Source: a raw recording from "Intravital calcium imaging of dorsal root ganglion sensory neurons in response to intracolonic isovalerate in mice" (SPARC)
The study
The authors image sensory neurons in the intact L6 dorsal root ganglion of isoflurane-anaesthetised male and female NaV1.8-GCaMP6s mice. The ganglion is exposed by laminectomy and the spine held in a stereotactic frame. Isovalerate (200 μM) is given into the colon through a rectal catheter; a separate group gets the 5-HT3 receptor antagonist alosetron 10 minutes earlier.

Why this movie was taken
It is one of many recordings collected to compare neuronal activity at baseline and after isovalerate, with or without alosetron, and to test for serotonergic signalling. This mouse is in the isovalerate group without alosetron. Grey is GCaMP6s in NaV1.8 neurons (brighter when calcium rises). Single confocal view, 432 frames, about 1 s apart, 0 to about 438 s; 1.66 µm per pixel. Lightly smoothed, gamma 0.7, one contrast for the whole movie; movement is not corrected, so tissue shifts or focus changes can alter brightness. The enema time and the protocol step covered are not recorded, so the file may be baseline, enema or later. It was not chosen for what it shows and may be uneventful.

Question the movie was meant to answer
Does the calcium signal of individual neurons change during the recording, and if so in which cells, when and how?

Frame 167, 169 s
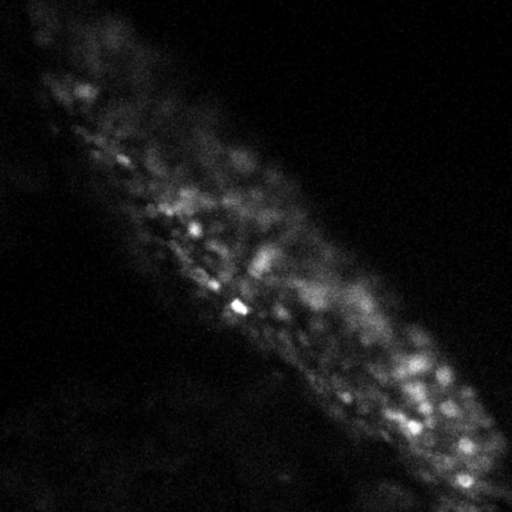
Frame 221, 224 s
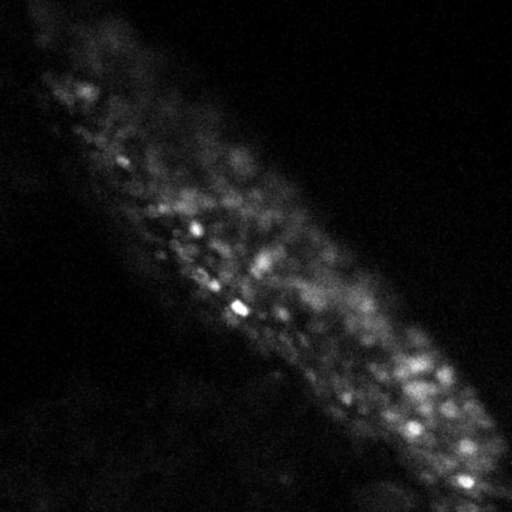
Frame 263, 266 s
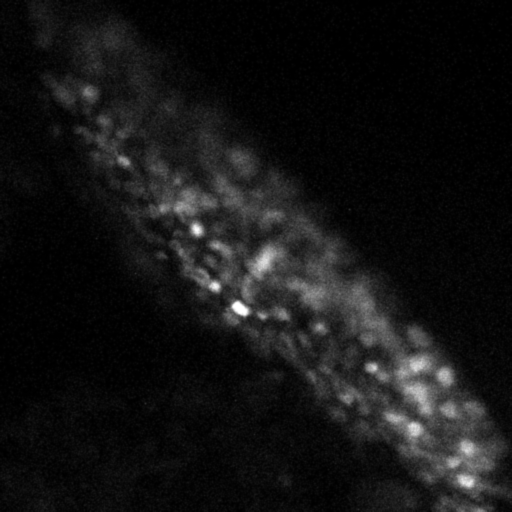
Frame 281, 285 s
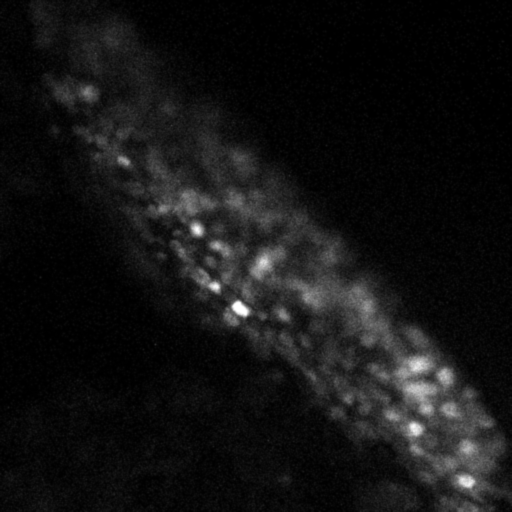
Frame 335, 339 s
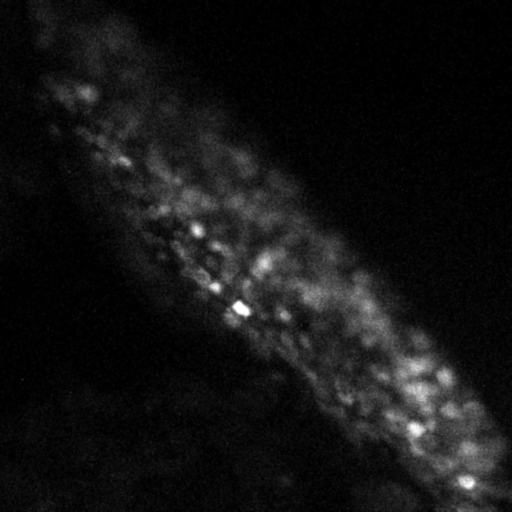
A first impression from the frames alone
One-off synchronous burst in mostly silent neurons that largely spares the ongoing bursters. At 265-266 s scattered, previously dim somata brighten within 1-2 s. They peak at 267-269 s and are near rest by about 280 s. In the sheets, several small somata away from the crowded end stand out at 266 s but not at 262 s, and have faded by 274 s, with no shift of the tissue. The brightest mid-ganglion somata and the large clustered somata do not join. The cells that respond are therefore largely a different set from those cycling every 30 s or so. Known: one peripheral stimulus can excite many afferents at once. Inference: a brief common input such as a colonic contraction, distension, catheter movement or handling reached a quiet, probably higher-threshold group. Spread through glia or local coupling is less likely given the scatter and near-simultaneous onset. No stimulus time is recorded.

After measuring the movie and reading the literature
Twenty-one scattered, mostly quiet sensory neurons brighten together once
In one living mouse's sensory ganglion, about 21 widely scattered and mostly quiet nerve cells brightened within about two seconds, once in seven minutes; a shared brief input from the body is the likeliest cause, but no stimulus was recorded and the cause is untested.

What cannot be tested comes first. No enema time, pressure, breathing or handling log exists, so the cause of this event is inference, and 'higher threshold' is unmeasured.

What is seen: once, at about 266 s, 21 separate somata brightened together, against a maximum of 4 in any other window of the movie. Their shared transient shape is not matched by any of 2,000 time-shuffles. Half-rises fall mostly within two frames, the signal halves in about 4 s and is gone by about 280 s. The tissue shifts by no more than 0.1 pixel; no frames are repeated, and earlier jerks came with at most 3 blobs. Background 20 or more pixels from responders rose 2.2%, within its usual variation, although one small region further off rose 14.7%, unexplained. A single confocal view with light smoothing could not create this; it could only blur neighbours, and merging them costs one cell.

The responders span most of the ganglion, are not clustered (p=0.34) and show no order that 1 Hz sampling could reveal. A shared input along many axons fits better than spread between neighbours, but irritation of the exposed root would look alike.

The claim that ongoing bursters are spared as a group does not hold. Four of 45 bursters had an onset in the window, against 6.2±2.2 from their own rhythm; 13 of 201 other ROIs did, so only about 3 extra bursters were expected and their absence proves nothing. With event-blind ROIs, participation does not differ by activity (p=0.52), and a mean-image set leans the opposite way (4 of 22 against 8 of 137, p=0.065). Those sets also weaken the burst, to 14 onsets against a highest shuffle of 14, and 10 against 9. Seventeen of 24 responders being silent elsewhere resembles 167 of 250 in the pool; sizes do not differ. The brightest soma is clipped, and some bright clustered cells rise modestly.

None of five other movies has an event this large; the largest counts are 9 and 8. Smaller coincidences beat shuffling in two, one with alosetron. Nothing ties this to isovalerate.

In print, one stimulus activating many DRG neurons is ordinary (PMC5106201; PMC6513768). Spontaneous clustered firing is reported in adjacent cells of nerve-injured ganglia, never in uninjured ones (PMC12140901). What is left is one dispersed volley in one movie, for which an unlogged stimulus is the simpler explanation.

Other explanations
All percentages are my judgement; no stimulus test was possible. 1. Named inputs, all within the best explanation: visceral contraction about 25%, enema or catheter about 20%, other touch, handling or a twitch about 20%. For a twitch: the preparation jerks at frames 62-147. Against it: those jerks came with at most 3 blobs and there is no jerk at the event. Against a purely high-threshold colonic group: such cells cluster caudally in L6, others are widespread (PMC6513768). 2. Input from within the ganglion or root (vascular motion, sympathetic fibres, irritation of the exposed root or nerve): about 20%. For: sporadic, abrupt; an exposed root would also give scatter. Against: published clustered firing is of adjacent cells in nerve-injured ganglia and never seen in uninjured. 3. Glial or neighbour coupling: about 10%; no clustering, but 1 Hz sampling cannot exclude a fast spread, and the 7.6% neuropil rise does not exclude satellite-cell coupling (the sensor is in neurons only). 4. Focus or motion artefact: about 2%. 5. Chance coincidence: <0.1% (0 of 2,000 shuffles). Remainder unspecified.

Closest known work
Nearest opened: PMC12140901 (passages): spontaneous synchronous firing of DRG neurons in vivo; same: sporadic, abrupt, multicellular; differs: adjacent cells, nerve-injured ganglia, never in uninjured ones. What is left as new is only a dispersed volley in an L6 ganglion without intended nerve injury, n=1 event in 1 movie, with an unlogged stimulus not excluded. PMC5106201 (passages): pinch, cold or heat on the paw activates L4 neurons in GCaMP mice; same: many cells answer one stimulus; differs: known stimulus. PMC6513768 (passages): colorectal distension or flow activates L6 neurons ex vivo, mucosal and low-threshold ones widespread; differs: ex vivo, controlled. PMC11017743 (passages): about 8-10% of L4 neurons spontaneously active in controls; no volley found in passages read. PMC6625980 (passages): awake DRG imaging, no such volley in passages read. PMC6824308 (passages): intracolonic irritants, no in vivo DRG imaging in passages read. PMC8776619 (Zheng 2022, original cluster-firing paper): tried, not in the open collection.

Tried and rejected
Plane shift or jerk at 265 s: rejected. Repeated or spliced frames: none identical. Double-counted cells: merging changes 22 blobs to 21 and 24 ROIs to 22. Equal brightening of background: rejected away from responders (+2.2%, sd 1.9%), with the 14.7% patch beyond 60 px left unexplained. Onset wave: none detectable at 1 Hz. Spatial clustering: none. Distinct small-cell class: not found. Phase reset of cyclers: onsets in the next 7, 12, 20 frames 5, 10, 15 against 4.8, 8.3, 14.0. Selective sparing of bursters: not separable from random recruitment, and leaning the other way with one ROI set. Smoothing and gamma: gamma was inverted before measuring; light smoothing blurs neighbours but cannot synchronise cells across about 900 µm in a single confocal view without projection; one-second frames hide onset order.

